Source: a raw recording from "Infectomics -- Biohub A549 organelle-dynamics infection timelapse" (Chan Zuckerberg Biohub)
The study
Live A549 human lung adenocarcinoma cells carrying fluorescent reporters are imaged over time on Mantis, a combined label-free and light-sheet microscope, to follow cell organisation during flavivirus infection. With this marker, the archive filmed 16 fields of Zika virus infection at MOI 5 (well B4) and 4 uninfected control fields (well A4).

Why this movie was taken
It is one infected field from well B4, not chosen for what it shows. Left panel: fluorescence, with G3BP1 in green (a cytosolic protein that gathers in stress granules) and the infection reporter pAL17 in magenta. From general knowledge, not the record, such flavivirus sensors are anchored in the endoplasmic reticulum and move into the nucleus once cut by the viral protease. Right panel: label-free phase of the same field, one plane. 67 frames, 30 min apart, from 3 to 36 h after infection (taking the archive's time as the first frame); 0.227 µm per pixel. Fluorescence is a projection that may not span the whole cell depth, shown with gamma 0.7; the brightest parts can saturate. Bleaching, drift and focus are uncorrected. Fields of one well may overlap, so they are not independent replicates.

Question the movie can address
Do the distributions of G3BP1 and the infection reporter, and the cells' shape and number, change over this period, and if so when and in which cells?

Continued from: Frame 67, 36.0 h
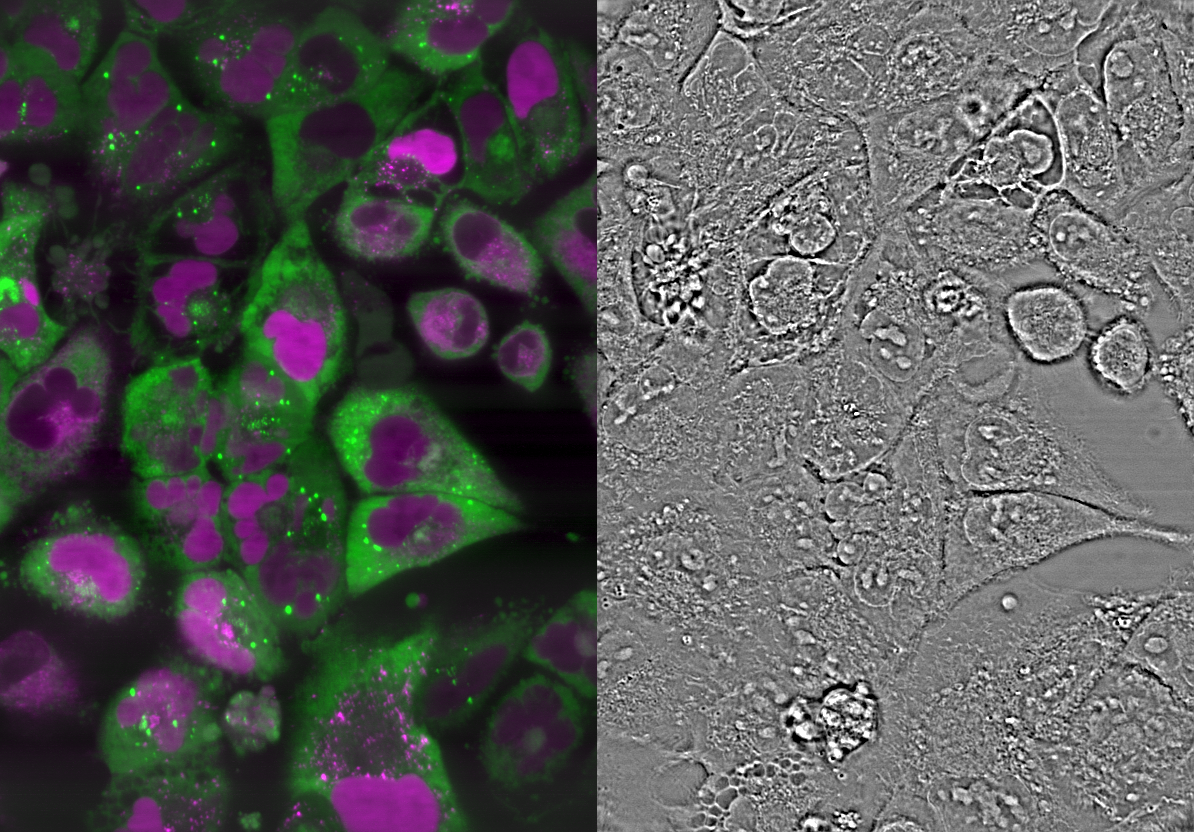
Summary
A549 cells under Zika exposure keep growing and dividing while their organisation changes, cell by cell. Early on, G3BP1 is diffuse and excluded from nuclei, and the reporter sits mainly in cytoplasmic puncta, consistent with ongoing translation and uncleaved sensor. Cells round, divide and respread repeatedly, first by 8.5 h and still at about 36 h.

From about 16.5-17 h, some nuclei gain reporter, consistent with viral protease releasing a nucleus-targeted fragment. The central cell loses this pool at mitosis (19.0-19.5 h) and its daughters regain it by 21.0 h. Other cells fill without dividing between 25.5 and 31 h, and the free-edge pair fills last, by 35-36 h.

G3BP1 foci become evident from 20 h and spread from 21.5 h, mainly among reporter-positive cells; they are probably stress granules. One dim-nucleus upper-island cell collapses at 24.5 h, then reporter-positive cells die by 31.0 and 33.0 h, fragmenting into blebs or residues. Large clear vacuoles open in other reporter-positive cells from 30.5 h.

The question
Yes for what changes and when. Reporter is mostly extranuclear at 3.0-16 h, enters selected nuclei from about 16.5 h and is widespread by 31.0-36.0 h. Foci follow in the central daughters at 21.5 h, the bright pair's right cell at 25.0 h, lower-island cells from 29.0 h and the free-edge pair from 34.5 h (lower cell) and 36.0 h (upper cell). Counts of compact G3BP1 spots rise about three- to fourfold after 19.5 h. Division raises cell number locally, while deaths at 24.5, 31.0 and 33.0 h remove cells; a total count is unreliable because cells cross the field edge.

The link to infection is supported but not complete. Two uninfected fields, imaged identically to 36 h, keep diffuse G3BP1 and cytoplasmic reporter, with no rise in spots and no large vacuoles, whereas a second infected field shows all three changes. Divisions and occasional dead cells occur in uninfected fields too, so those are not specific. Each condition comes from one well, and without a viral-protein stain or granule and death markers, neither protease cleavage nor the mode of death is proven.

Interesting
1. Nuclear reporter usually precedes G3BP1 foci, by hours in the bright pair and the free-edge pair. The exceptions are two dim-nucleus upper-island cells with foci at 20-22 h and from 34.0 h. They carry little reporter, so infection could be hidden, or the foci could be a bystander response, as described for another virus (PMC8976915). Foci are also notable because Zika disrupts arsenite-induced stress granules in other work (PMC6613768). Confidence in the order is moderate. Viral RNA staining, a second granule marker and cycloheximide, which dissolves dynamic granules, would test it.

2. Cells with probable protease readout complete mitosis, and their daughters reload nuclear reporter within about an hour. Infection may therefore be inherited without immediate arrest. Division is near certain; inheritance of infection is a guess. Lineage tracking with viral-protein staining and a protease-dead sensor would test it.

3. Two late fates differ: some cells break into blebs, others swell with large vacuoles and stay in place. Zika causes both apoptosis and vacuole-forming, paraptosis-like death elsewhere (PMC6971992). Confidence is high that vacuoles form in at least two cells, low for their origin. An endoplasmic reticulum marker and a caspase reporter would separate the two.

4. Strong blebbing or contraction is often survived, as in the detached pair and the lower-left cell at 32-36 h, suggesting reversible cortical contractility rather than committed death. Blebbing cells also occur without virus. Confidence is high for survival, low for mechanism.

